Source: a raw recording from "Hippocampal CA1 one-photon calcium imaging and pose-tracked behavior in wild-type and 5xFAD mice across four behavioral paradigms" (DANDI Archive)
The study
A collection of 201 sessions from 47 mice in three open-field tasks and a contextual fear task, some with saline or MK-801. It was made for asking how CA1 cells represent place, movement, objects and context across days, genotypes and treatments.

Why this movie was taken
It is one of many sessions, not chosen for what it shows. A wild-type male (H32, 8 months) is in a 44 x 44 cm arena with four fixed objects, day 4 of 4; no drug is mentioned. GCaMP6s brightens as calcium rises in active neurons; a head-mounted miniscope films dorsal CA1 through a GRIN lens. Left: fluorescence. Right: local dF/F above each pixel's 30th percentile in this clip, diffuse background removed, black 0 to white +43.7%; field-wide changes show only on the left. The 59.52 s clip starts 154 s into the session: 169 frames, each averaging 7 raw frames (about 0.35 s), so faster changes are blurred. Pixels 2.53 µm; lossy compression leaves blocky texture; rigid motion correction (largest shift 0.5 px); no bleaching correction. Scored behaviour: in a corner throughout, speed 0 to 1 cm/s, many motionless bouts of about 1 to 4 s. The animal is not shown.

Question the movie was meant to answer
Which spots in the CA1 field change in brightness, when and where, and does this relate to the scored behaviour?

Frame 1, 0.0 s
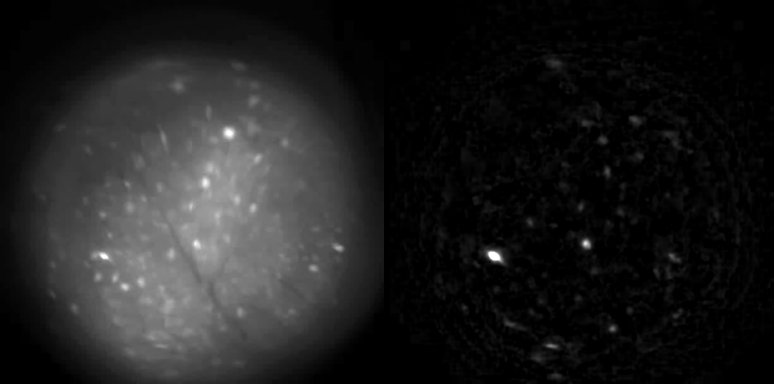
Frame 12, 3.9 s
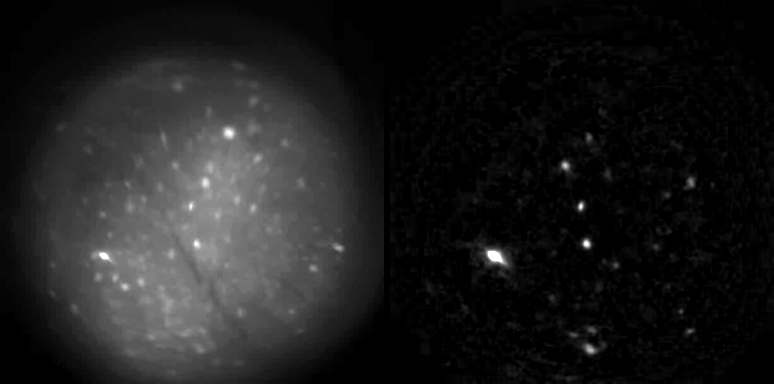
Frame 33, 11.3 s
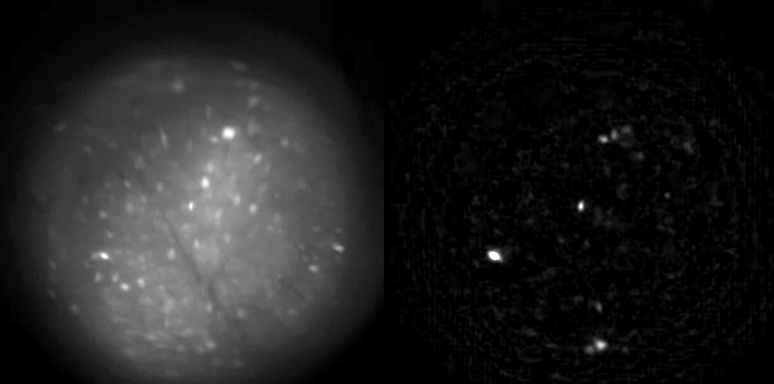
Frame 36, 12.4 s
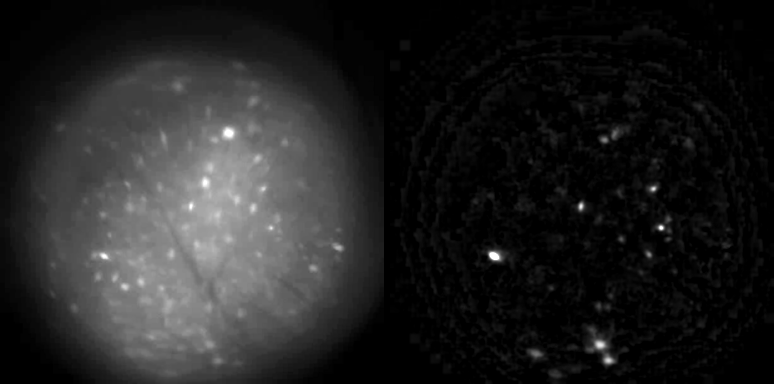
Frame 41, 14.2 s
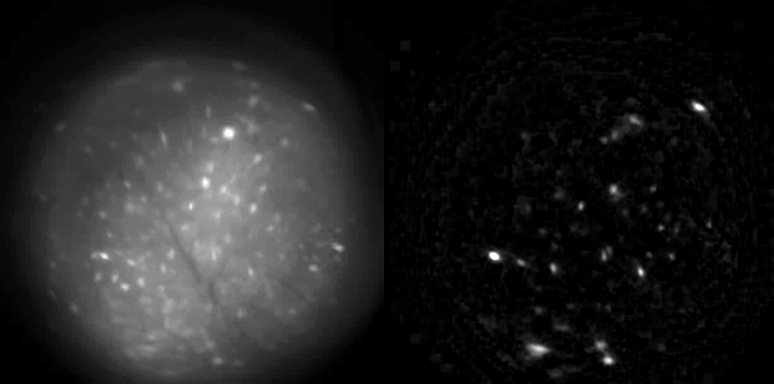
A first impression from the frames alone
CA1-wide fluorescence rises within a frame or two of the mouse stirring, without locomotion. Seen and measured in the notes: the haze starts rising within about 0.6 s of the end of 13 of 15 motionless bouts, its frame-to-frame change follows scored movement (r = 0.64), and the mouse stays at 0 to 1 cm/s in one corner. Established: small movements in immobile mice raise theta and lower ripple rate [PMC13400744]. Inference: arousal-linked input drives neuropil and deeper cells. The onset looks early for a blood response, and more blood should absorb light and dim the haze rather than brighten it. Many analyses subtract this signal as background.

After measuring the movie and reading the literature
Hippocampal glow rises when a resting mouse stirs
In one resting mouse, the diffuse calcium-indicator glow over the imaged hippocampal field rose within about half a second of 13 of 15 small stirs and faded in all 16 still periods, most likely because out-of-focus nerve cells and fibres become more active, although no control for non-calcium light was available.

What cannot be shown comes first: without a calcium-independent channel, GFP control, pupil, head acceleration or field potential, neither a calcium origin nor arousal can be proved, and the resting version comes from one mouse in one clip.

What is seen: while the mouse sat in a corner, diffuse CA1 fluorescence varied by 37%. It rose after 13 of 15 ends of stillness and fell after 16 of 16 starts; shifting the bouts along the trace gave at most 11 and 13. The 13 held for thresholds from 0.5 to 2 grey levels; at 3 it was 10 against a maximum of 9. The average rise began within about 0.2-0.4 s, passed 5% at 1 s, and faded in stillness with a time constant near 2.5 s. Against it, two bouts failed, moving/still explains half the variance, and speed itself does not predict the haze here.

Is it a lamp artefact? A gain change must brighten static spots in proportion. Their contrast rose only 0.41 as much as the haze in 103 spots and 0.07 in the 34 quietest, whereas a synthetic gain returned 1.00. Light is therefore added around the spots, as out-of-focus tissue would do. Stray light or slow axial drift would also add light. The added light is greater where tissue is brighter and is shadowed by the vessel, which disfavours stray light; the image moved at most 0.14 px in plane. The source is thus probably calcium in unresolved fibres and defocused cells, but this is inference.

Does it repeat? The bout test could not be run elsewhere. In 5 of 5 other movies the haze follows filtered speed (r = 0.46-0.82, no shift of 29 as high). That needs filtering: raw speed passes in 4 of 5, haze change in 3 of 5. Haze also fluctuates almost as much in slow bins, and it was higher at the end of only 9 of 13 rears. I claim a movement-related haze in these six wild-type clips from five mice, not in 5xFAD or drugged animals.

Nearest known: whisking in immobile mice raises theta, cuts ripples and raises in-field place-cell firing (PMC13400744); small movements suppress ripples in rats (PMC12303588); and GRIN-lens background was argued to be a mean-field readout in striatum (PMC6338468). What is left as new is the stir-locked bulk rise in CA1 of a freely moving resting mouse. I found no paper plotting it in ten searches of open papers. It is real and tidy, expected in kind, and useful because pipelines discard it.

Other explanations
1. LED power or sensor gain changing with cable/head movement, about 3%. For: field-wide, lag about zero. Against: static spots do not scale (0.41 in 103, 0.07 in 34; synthetic gain 1.00); slopes differ at equal brightness.
2. Focus/brain displacement, about 7%. For: movement-locked and non-uniform; an added out-of-focus term fits the static-spot test too. Against: shift at most 0.14 px; fine structure rises rather than blurs with haze (r = 0.67); a smooth 2.5 s fall in stillness is unlike a jolt. Slow axial relaxation is not excluded.
3. Stray light with posture, about 5%. For: also additive; corners are clipped to black, so cannot rule it out. Against: added light is larger where tissue is brighter (r = 0.73) and is shadowed by the vessel.
4. Blood volume/oxygenation, about 4%. Against: early onset; more blood should dim the haze (established); vessel contrast unchanged. May shape the later fall.
5. Chance, below 1%.
6. Movement or sensory feedback versus arousal as neural driver: not separable here.

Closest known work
Nearest: PMC13400744 (opened in passages). Head-fixed immobile mice: whisker-pad motion marks an active substate with more theta and gamma, about 70% fewer ripples, and about 1.7-fold in-field place-cell firing; out-of-field cells did not rise. Same: small movement without locomotion switches CA1 state. Differs: electrophysiology, no bulk calcium. Left as new: a field-wide calcium-indicator rise at stirs in a freely moving resting mouse.
PMC6338468 (opened): GRIN-lens GCaMP6s background in striatal cholinergic neurons, synchronous across the field, argued to be a mean-field readout. Same kind of signal; different region and cells.
PMC12303588 (opened): small movements suppress ripples in head-fixed rats; no calcium.
PMC11023929 (opened): dentate spikes at rest accompany facial movement and arousal; axo-axonic cell calcium rises. Different cells.
PMC6428725 (opened): CA1 interneuron calcium in locomotion vs immobility; single cells.
PMC8160329 (opened): hippocampal neuropil/soma calcium and vessels; no stir alignment in passages read.
PMC12509495 (opened): septal cholinergic activity follows log speed and state switches; candidate driver.
PMC9950142 (opened): cortical neuropil calcium follows field potential and anaesthesia level.

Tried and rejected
Could projection, averaging or excerpting make it? Unlikely: the left panel has fixed contrast and no background subtraction; 7-frame averaging blurs onsets by 0.35 s but cannot make a 2.5 s fall; black clipping inflates relative rim amplitude only; the clip was not chosen for this, but one minute gives just 15 bout ends. Lossy compression adds blocks, not a 37% swing.
Travelling wave: block lags about +/-0.03 s. Pure lamp gain: rejected. Motion: rejected for in-plane shift. Blood: vessel contrast flat. Visible-cell onsets as cause: weak (r = 0.20 with movement, 0.22 with haze change). Speed in the main movie: fails. Rearing as a trigger: mixed, 9 of 13. Low-speed bins do not quiet the haze in other movies: its CV at up to 2 cm/s is nearly that of the whole clip in 5 of 5 (e.g. 0.044 vs 0.043), so speed is not its only driver. Rim as refuting control: shows the rise but is not tissue-free.

